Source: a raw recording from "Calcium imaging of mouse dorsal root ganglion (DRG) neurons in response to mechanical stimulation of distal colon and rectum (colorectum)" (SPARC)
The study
The authors image DRGs still connected to the colorectum ex vivo, applying mechanical stimuli (distension, mucosal shear) and then chemicals, to characterise colorectal afferents and where their cell bodies lie.

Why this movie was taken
It is one of many recordings across mice, ganglia and stimuli, not chosen for its content. S1 DRG, female mouse, 21.7 weeks, zymosan group. The file name gives the stimulus as mucosal shear (fluid flow along the colorectal lining); onset times are not recorded. "Lyr2" is unexplained. VGLUT2 sensory neurons express GCaMP6f (brighter when calcium rises); widefield. Only a small share of the neurons serve the colon. Top: fluorescence as deposited, reduced in size. Bottom: same field, aligned, each spot's rise over baseline relative to its surroundings (black none, white 4%), lightly smoothed in space and time. It hides field-wide changes; movement, focus shifts or debris can light it up, and rings or crescents during shifts are probably dust. 175 frames, 0 to 34.8 s, one kept in 12 of 2100, so brief events can be missed. Scale not recorded; the record's pixel size and frame rate do not fit this file.

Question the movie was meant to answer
Do any neurons in this ganglion change their calcium signal during the recording, and if so, which and when?

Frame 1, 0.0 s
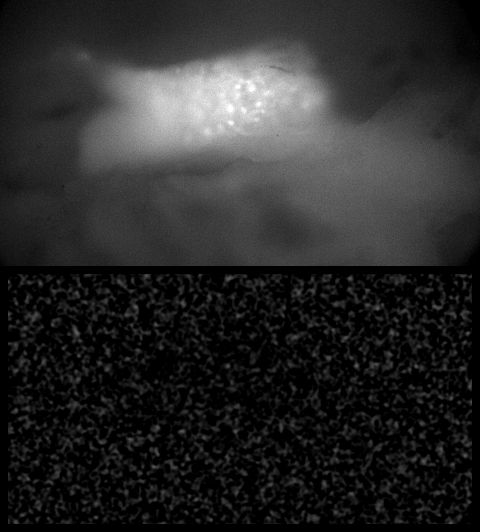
The ganglion holds the cell bodies of sacral sensory neurons, each pseudounipolar: one axon branch runs out to a target such as skin, muscle, bladder or colon, and the other runs into the spinal cord. In colorectal afferents, shear along the mucosa would be expected to open mechanically gated channels in the endings, directly or through signals from the epithelium. If the resulting spikes reach the soma, voltage-gated calcium channels open and GCaMP6f brightens within a fraction of a second, then fades more slowly as calcium is cleared. The experiment asks which somata receive such spikes; most should stay silent because few serve the colon. Zymosan, usually used to inflame the colon, may have sensitised these afferents, but one recording cannot show that.

At this moment the neurons appear to be at rest. A cluster of rounded somata stands out in one part of the ganglion, within a diffuse glow probably from deeper, out-of-focus neurons and axons. Their steady brightness may reflect indicator level, depth or resting calcium, so a bright cell is not necessarily a firing one. The rise map supports quiet: it shows only fine noise across ganglion and surrounding tissue alike, with no soma-sized signal. Whether flow has begun is unknown.

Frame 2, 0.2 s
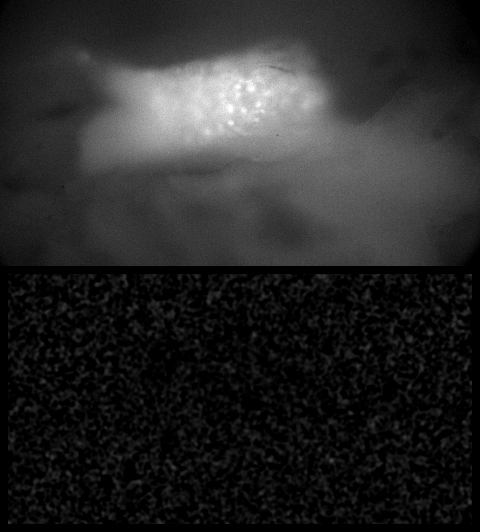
The sacral neurons remain at rest: over this fifth of a second no soma raises its calcium detectably, and the same cluster of cell bodies keeps its pattern of brighter and dimmer cells. The rise map again holds only fine grain, no stronger over the ganglion than over the tissue around it. The grain is fainter than before, but it fades across the whole field, so this is a change in noise, not neurons falling quiet.

A burst of spikes reaching a soma would probably have begun to brighten GCaMP6f within this interval, so none of the visible cells seems to have received a strong volley. One or two spikes could still pass unseen, since they may add too little calcium to lift a soma above the out-of-focus glow. The silence fits either a colon not yet sheared or afferents that have not responded, and it gives a baseline for later frames.

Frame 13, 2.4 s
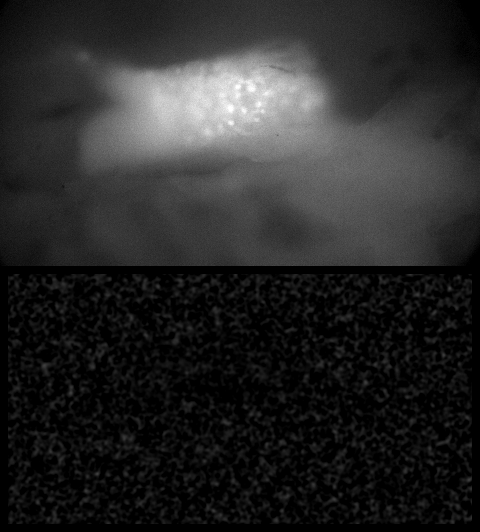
The sacral neurons stay at rest for another two seconds: no soma in the visible cluster raises its calcium above the noise, and the cells keep the same order of bright and dim. GCaMP6f typically takes several hundred milliseconds or longer to fade after a burst, so a strong volley reaching one of these in-focus cells should have left a trace in at least one sampled frame. This makes the silence firmer than the earlier fifth of a second could, though single spikes and deep, blurred somata remain untested.

The only local rise is a very faint patch between about 0.6 and 1.2 s, just outside the ganglion beyond its tapered end. No cell bodies are visible there and it is barely above the grain, so it is probably noise or something drifting in the bath. Either shear has not started, or it has not yet driven these neurons detectably.

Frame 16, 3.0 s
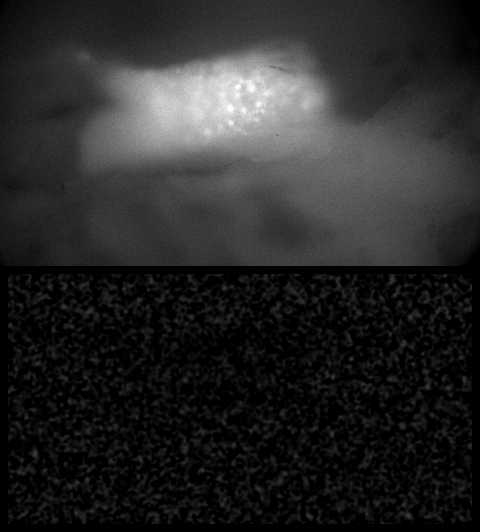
The sacral neurons remain at rest through another 0.6 s: no soma in the cluster shows a calcium rise that stands out or persists, and the brighter and dimmer cells keep their order. The rise map holds only grain that reshuffles from one sampled frame to the next. Calcium from a strong volley would be expected to linger in the same cell body across several of these frames.

The grain is, if anything, finer and darker over the bright ganglion than over the dim tissue around it, probably because more light makes the fractional noise smaller. A modest rise in an in-focus soma should therefore be easier to see here than in the surroundings, which strengthens the case for quiet in the visible cells. It does not distinguish flow that has not yet begun from afferents that have not responded, or whose cell bodies lie elsewhere.

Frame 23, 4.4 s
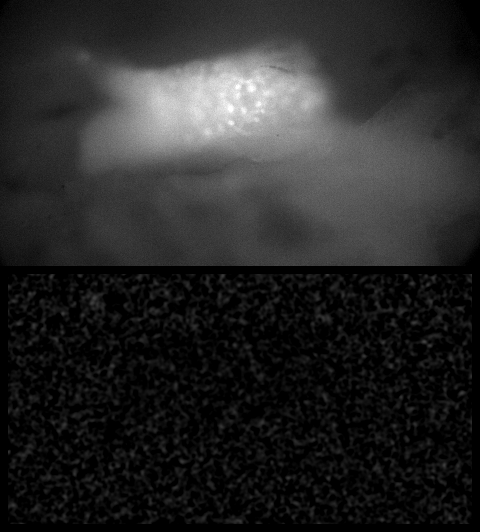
The visible sacral neurons still show no calcium response: between 3.0 and 4.4 s no soma in the cluster rises above the grain, so none appears to have received a strong volley.

The one local change lies outside the ganglion, just off its tapered end, where no cell bodies can be seen. A faint patch emerges at about 3.6 s and is still present at 4.4 s, and from about 4.0 s a small area beside it is darker than the usual grain. Unlike the reshuffling noise, it holds its place over several sampled frames. A firing neuron should brighten without dimming its neighbour, so this pairing fits better with a slight displacement of blurred material, perhaps debris or loose tissue near the nerve root. Moving bath fluid could cause that, but the frames cannot show whether shear has begun in the colon. Single spikes and deep somata remain untested.

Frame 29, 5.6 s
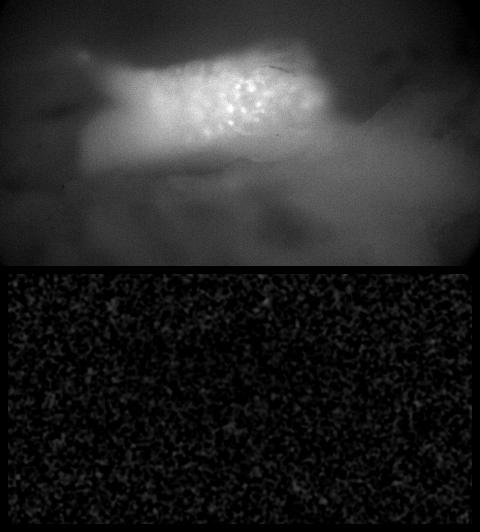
The visible sacral neurons remain at rest from 4.4 to 5.6 s: no soma in the cluster shows a lasting, soma-sized calcium rise, and the brighter cells are still the same ones. Faint specks within the ganglion and along its upper margin come and go at the level of the grain. A strong volley would be expected to leave a clearer rise that decays in one cell body, so these do not count as responses.

Off the tapered end, the patch beyond the cell bodies lasts until about 4.8 s and is lost in the grain by 5.0 s, and a different faint patch lies nearby at 5.6 s. This shifting, outside any visible soma, favours drifting or slightly displaced material over a neuron, though noise could explain the newer patch. The neurons' quiet still cannot separate shear not yet applied from shear that failed to drive these cells.

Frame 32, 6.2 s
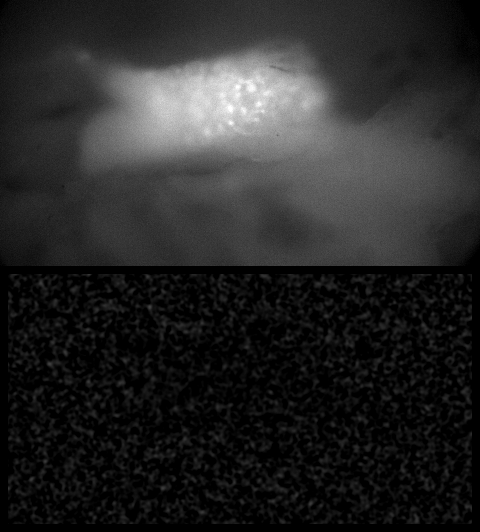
The visible sacral neurons stay at rest from 5.6 to 6.2 s: no soma in the cluster shows a calcium rise that holds its place and decays as a volley would, and the brighter cells remain the same ones. The speck at the ganglion's upper margin at 5.6 s has faded into the grain, with no decaying signal left behind, which supports reading it as noise rather than a firing cell.

Off the tapered end, the newer faint patch is still there at 5.8 s, weaker at 6.0 s and lost by 6.2 s. That brief persistence slightly favours displaced material over pure noise, although smoothing in time can also carry noise across neighbouring frames. It lies where no cell bodies are visible, so it is not evidence of an afferent response. Shear may not have begun, or may not have driven these cells detectably.

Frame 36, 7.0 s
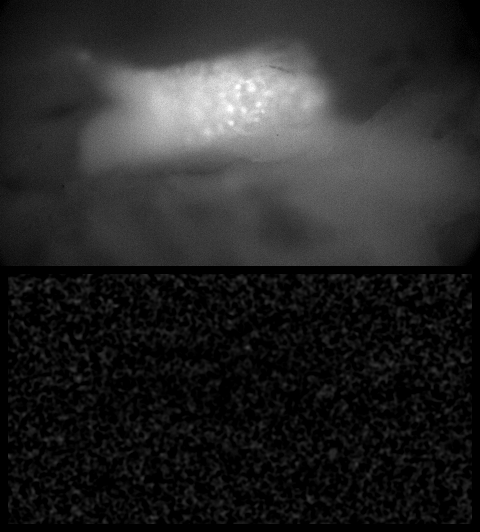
The visible sacral neurons still show no convincing spike-like calcium response between 6.2 and 7.0 s. The one candidate is a speck within the soma cluster, among its upper bright cells, that is already faint at 6.6 s and stands slightly above the grain by 7.0 s. It has been creeping up in the same place for two seconds or more, to a rise of only about 1%. Spikes reaching a soma should let calcium in within a fraction of a second, so so slow a climb suits a slight change in focus or position beside a bright cell, or a slow drift in resting calcium, better than a volley. I would not call it a response.

A weak patch in the tissue beside the ganglion keeps roughly the same position from 6.6 to 7.0 s, and another appears near the ganglion's lower margin at 7.0 s. Neither matches a visible cell body, so noise or slight movement of blurred tissue is likelier than firing. Whether shear has begun remains unknown.

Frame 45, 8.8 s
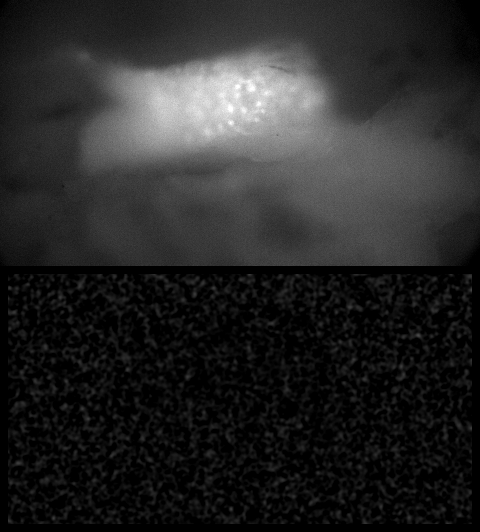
The ganglion itself moves at the end of this interval: from about 8.2 s ganglion, nerve stump and surrounding tissue all begin to shift together, by a small fraction of a cell's width. The colorectum is still attached, and in distension recordings of this same ganglion such shifts come as four pulls of about five seconds, matching the stepped pressure stimulus used in published work with this kind of preparation [PMC6513768]. The shift therefore probably marks fluid starting to flow through the colon, although flow itself was not recorded.

The visible sacral neurons show no spike-like response yet. The candidate among the upper bright cells reaches its faint maximum at 7.2 s, about 1%, and sinks slowly towards the grain by 8.8 s. A rise and fall spread over several seconds, without an abrupt start, fits slow drift of focus or resting calcium better than spikes. The weak patch beside the ganglion disappears by 7.6 s. Off the tapered end another faint patch shows at 8.2 and 8.4 s, where no cell bodies are visible.

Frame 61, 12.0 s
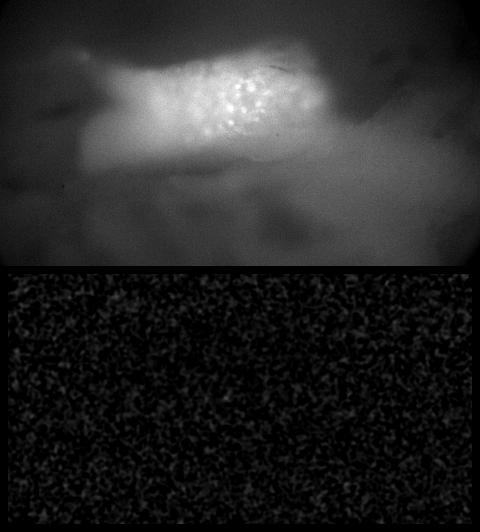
One sacral neuron probably fires here, the first convincing response in the recording. At the lower edge of the cluster, a compact, cell-sized rise appears at about 10.2 s, holds at a low level to 10.8 s, climbs to about 2.6% at 11.4 s and is still clearly present at 12.0 s, always in the same place. A step followed by a larger rise fits one or a few spikes and then a short group: calcium enters through voltage-gated channels within a fraction of a second, and each volley adds to what has not yet been cleared. The cell is dim at rest and does not stand out as a distinct body, so brightness was no guide to which neuron would respond; out-of-focus glow also dilutes its rise.

The nearby visible somata change by no more than about 0.4% while it peaks, which argues against tissue movement. The firing begins about two seconds after the tissue started to shift, a shift that is still slowly growing. If the shift marks flow, the cell may be a colorectal afferent excited by shear. Coincidence, another target or a tug on its nerve remain possible. The other visible neurons remain at rest.

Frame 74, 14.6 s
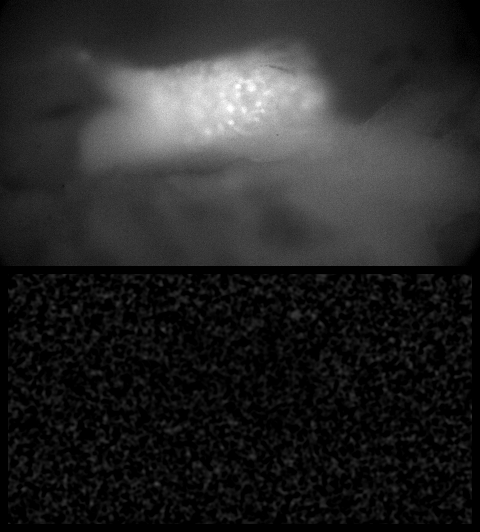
The one neuron that probably fired near 11.4 s has returned to rest and does not visibly fire again up to 14.6 s. The trace of its rise left at 12.0 s sinks into the grain, as expected once spiking stops and pumps, exchangers and mitochondria clear the calcium. Sustained firing should have held GCaMP6f up or raised it again, so this fits a short group of spikes better than continuing discharge. If shear was already flowing, the cell either adapted or was driven only briefly; a spontaneous burst fits as well.

The other visible somata keep their pattern and show no lasting rise, so no recruitment of further cells is detectable. A faint patch at the ganglion's upper margin at 14.6 s matches no distinct soma and is barely above the grain, so noise or slight movement of the tissue edge is likelier than firing.

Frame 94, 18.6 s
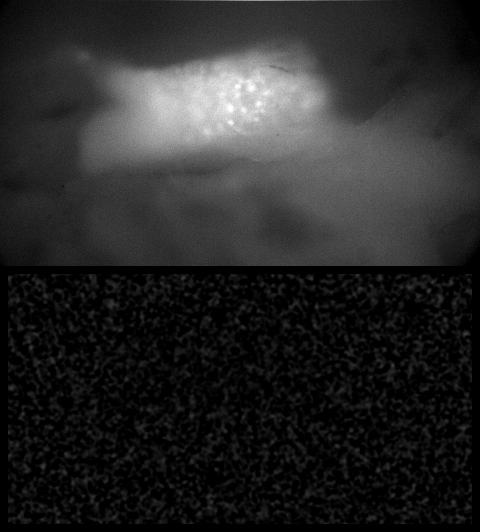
The neuron at the lower edge of the cluster probably fires again: a compact rise in exactly the place that lit near 11.4 s emerges at 17.0 s, peaks at 17.4 s at about 1.5%, roughly half the earlier size, and has mostly gone by 18.0 s. The quick climb and one-second fall fit a smaller group of spikes, or a single one, letting in less calcium that pumps and exchangers then clear. Its return to the same spot makes a passing particle or chance noise unlikely for both events.

The two responses are six seconds apart, while the field stays in its shifted position. If that shift marks flow, this is an afferent driven weakly and intermittently rather than one that fired only at the onset and then adapted. Published pelvic nerve recordings, cited in imaging work on this kind of preparation, describe only a few spikes over seconds of stimulation near threshold [PMC6513768]. Occasional spontaneous firing could look the same.

The other visible somata show no rise that stands above the grain and keeps its place, so no neighbours are recruited. The faint patch at the ganglion's upper margin is gone by about 15.2 s without growing.

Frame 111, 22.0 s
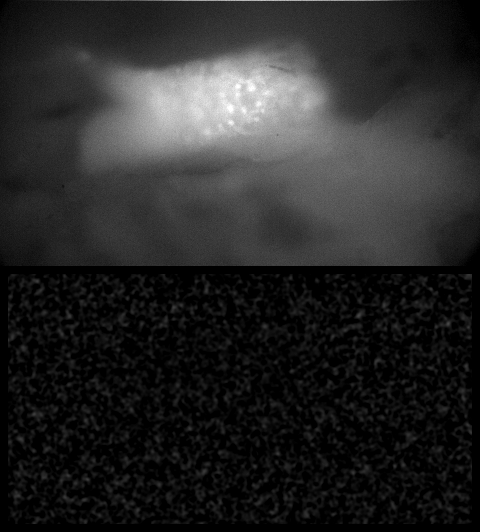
The same lower-edge neuron gives a third, weaker rise: it brightens at 18.8 to 19.6 s, by a little under 1%, in the place that lit near 11.4 and 17.4 s, and is lost in the grain by 20.2 s. So small a rise fits one or two spikes, following the previous group by only about 1.6 s. On its own it would be marginal, but its return to the same cell makes noise less likely. By 21.8 to 22.0 s the spot begins to lift from the grain again, which could be the start of another group.

The cell is therefore discharging intermittently while the tissue remains in its shifted position, with quiet gaps long enough for calcium to be cleared. The other visible somata keep their pattern of bright and dim and show no such rise.

Just above the tapered end, a weak patch shows at 19.8 s and is gone by 20.4 s, with fainter traces nearby at 18.6 and 21.4 s. No cell bodies are visible there, so blurred or displaced material remains likelier than firing.

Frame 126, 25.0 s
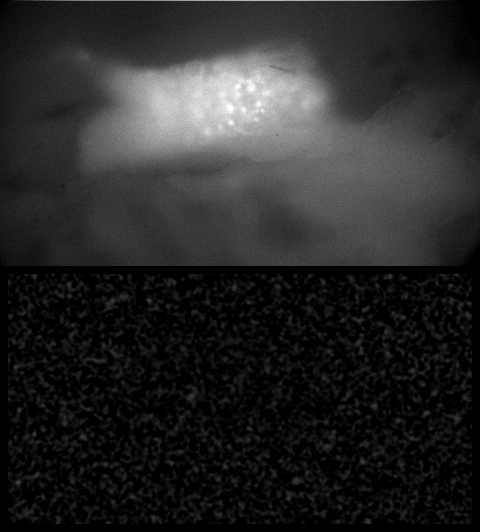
The lower-edge neuron fires again, as strongly as at first. Its rise builds over about a second from 22.0 s, peaks at 23.2 s at about 2.4%, and fades to the grain by about 24.6 s, within a fraction of a cell's width of where it lit near 11.4 and 17.4 s. This is one cell, not two neighbours. The gradual climb suits several spikes in succession, each adding calcium before the last has been cleared, rather than one sharp volley. The nearby bright somata again barely change.

A second neuron probably begins to respond as this fades. A broader, blurred rise appears at 24.6 s farther along the cluster's lower edge and holds at 24.8 and 25.0 s. In two other recordings of this ganglion, the same place gives compact, repeated rises, so a soma that can fire lies there, probably out of focus here. Blur spreads and weakens its signal, which reaches only about 1%. Two cells active within two seconds of each other, in shifted tissue, fit a shared drive such as flow, but may be chance.

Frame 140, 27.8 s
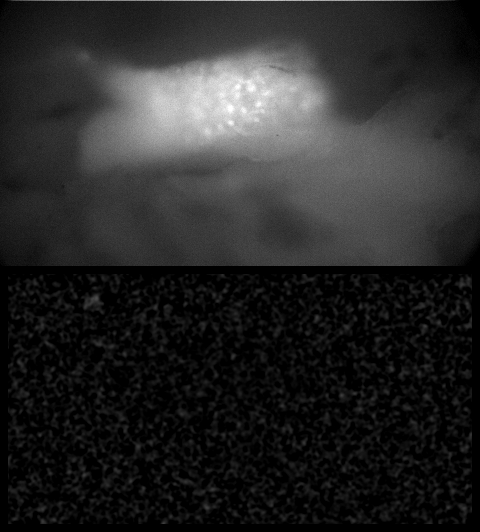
The second, blurred neuron probably fires once more before the field falls quiet. Its rise dims at about 25.4 to 25.8 s, returns in the same place at 26.2 to 26.8 s to almost the same height, and is gone by 27.4 s. Two rises about two seconds apart fit two short groups of spikes with partial clearance of calcium between them. The lower-edge neuron that fired at 23.2 s gives no further clear event.

From about 27.0 to 27.4 s the whole field springs back to where it lay before 8.2 s. Such an abrupt release probably marks flow stopping, with pressure or tension on the attached colon relaxing. The blurred cell's last rise was already falling, so it ends at about the same time as the supposed stimulus, although the shift itself might contribute to how its edge fades.

The compact patch at 27.8 s, just above the tapered end, appears directly after this release. It lies outside the ganglion with a darker spot beside it, as expected if blurred material or dust is displaced relative to the tissue, so it does not count as firing.

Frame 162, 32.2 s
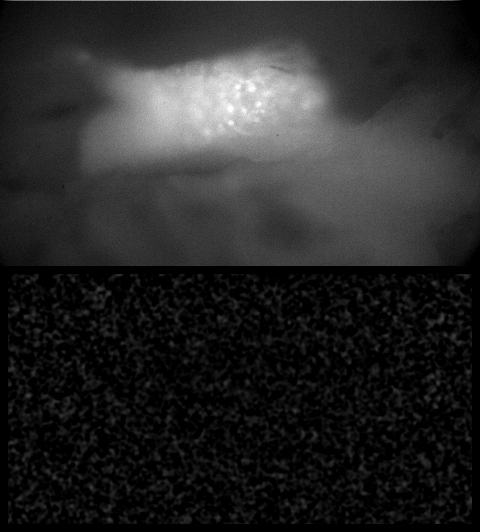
The visible sacral neurons stay at rest from 27.8 to 32.2 s: no soma in the cluster shows a calcium rise that stands above the grain and keeps its place. Neither the lower-edge neuron that fired repeatedly between 10 and 24 s nor the blurred one active near 24.8 and 26.6 s visibly fires again.

The field meanwhile stays where it was before about 8 s, so the quiet coincides with the tissue's release. If the shift marks flow, the afferents have stopped firing because their drive has stopped, as expected of mechanically gated endings without a lasting afterdischarge. The silence is now longer than most gaps between the lower-edge cell's earlier events, though a chance pause in spontaneous firing is still possible.

Above the tapered end, the patch at 27.8 s is gone by 28.6 s, and a weaker one shows nearby at 32.2 s. No somata are visible there, so displaced material or noise remains the likelier reading.

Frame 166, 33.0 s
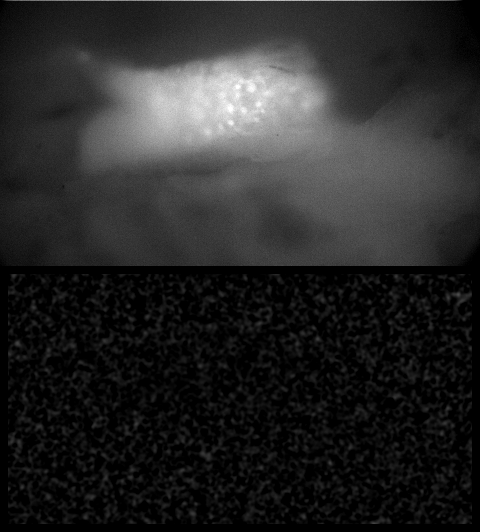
The visible sacral neurons stay at rest from 32.2 to 33.0 s. No soma in the cluster shows a calcium rise above the grain that holds its place, and neither the lower-edge neuron nor the blurred one beside the cluster visibly fires again. The tissue has not shifted again, so nothing suggests that flow has resumed.

The clearest change is a faint, elongated patch in the dim area far from the ganglion, at 32.8 and 33.0 s. It has no soma beneath it and is streak-like rather than cell-shaped, so drifting material or noise in this dark corner is likelier than firing. A small ring at the ganglion's upper margin at 32.8 s is largely lost by 33.0 s; noise or dust explains it better than a neuron, whose calcium should linger.

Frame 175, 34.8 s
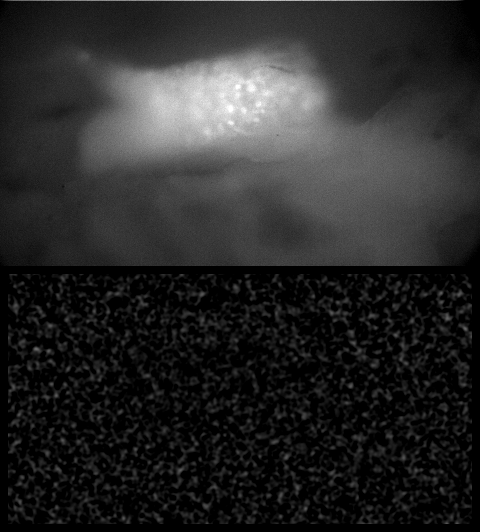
The visible sacral neurons end the recording at rest: from 33.0 to 34.8 s no soma in the cluster shows a calcium rise that holds its place. The grain strengthens at 34.8 s across ganglion and surroundings alike, as it did in the first frame, so it probably reflects less temporal averaging at the ends of the recording rather than many neurons firing together. The streak far from the ganglion has faded, which fits drifting material or noise.

Over the whole recording, one lower-edge neuron probably fired near 11.4, 17.4 and 23.2 s, with a weaker rise near 19.0 s, and a blurred second neuron near 24.8 and 26.6 s. All of this fell while the tissue was shifted, from about 8.2 to 27.2 s, and none in the seven seconds after its release. Such sparse, intermittent firing without recruitment suggests that the supposed flow drove only a few of these cells weakly. Because flow was not logged, coincidence or input from another target remains possible; single spikes and deep somata could still be missed.

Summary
Sacral DRG neurons carry signals from skin, muscle, bladder and colon to the spinal cord. When spikes reach a soma, voltage-gated calcium channels open and GCaMP6f brightens; the signal then falls as buffers, pumps and mitochondria lower the calcium. Most visible somata kept a steady pattern of brighter and dimmer cells throughout, so they probably received no strong volley.

From 0 to about 10 s no neuron gave a spike-like response. At about 8.2 s the ganglion and surrounding tissue began to shift together by a few percent of a cell's width, and at about 27.2 s they sprang back. In distension recordings of this ganglion, similar shifts come in four pulls of about five seconds, like the pressure steps, so here they probably mark the flow. During the shift one dim neuron at the cluster's lower edge rose repeatedly: about 2.6% at 11.4 s, 1.5% at 17.4 s, under 1% near 19.0 s and 2.4% at 23.2 s, each falling within about one to two seconds. A second, blurred neuron farther along that edge rose by about 1% at 24.8 and 26.6 s. No convincing event followed the release. Patches off the tapered end, where no cell bodies are visible, were probably displaced material or dust.

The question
Yes, probably. One neuron changed its calcium near 11.4, 17.4 and 23.2 s, with a weaker rise near 19.0 s. Confidence is high for the two largest rises, because they are compact, return to the same place and appear in the fluorescence as well as the rise map, while nearby somata barely change. It is moderate for 17.4 s and low to moderate for 19.0 s. A second neuron probably changed near 24.8 and 26.6 s, with moderate confidence: its signal is weak here, but a cell in that place fires clearly in two other recordings of this ganglion. No other visible soma responded convincingly. Single spikes, deep cells and events between sampled frames could be missed, and a change shared by the whole field would be hidden. All the events fall within the tissue shift, which suggests but does not prove that shear drove them.

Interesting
1. Firing was confined to the time when the tissue was shifted, starting about two seconds after the shift began. Weakly driven, slowly firing colorectal afferents would behave this way, and published pelvic nerve recordings describe only a few spikes over seconds of stimulation near threshold [PMC6513768]. Confidence in a link to flow is low to moderate: these are few events in one trial, and tension on the nerve could act in place of shear. A logged flow valve, repeated trials and trials without flow would test this.

2. The lower-edge neuron gave no clear rise in the distension recording with the same "Lyr2" label, although another soma brightened strongly there. Responding to shear but not distension is how mucosal afferents are classified, and the class that responds to both was not found in S1 in earlier work [PMC6513768]. Confidence that this cell is a mucosal afferent is low, from one recording of each kind. Alternating shear and distension at a fixed focus would test it.

3. Neighbouring visible somata changed by no more than about 0.5% while the lower-edge neuron peaked. Colonic inflammation by another agent raised coupling among satellite glia in mouse DRG, and coupling between neurons from 0.7% to 12.1% of cells [PMC4602093]; no spread is detectable here, despite the zymosan group. Confidence is moderate for the visible cells, low for coupling in general. Stimulating one soma while imaging its neighbours, with and without a gap-junction blocker, in zymosan and control mice, would test this.

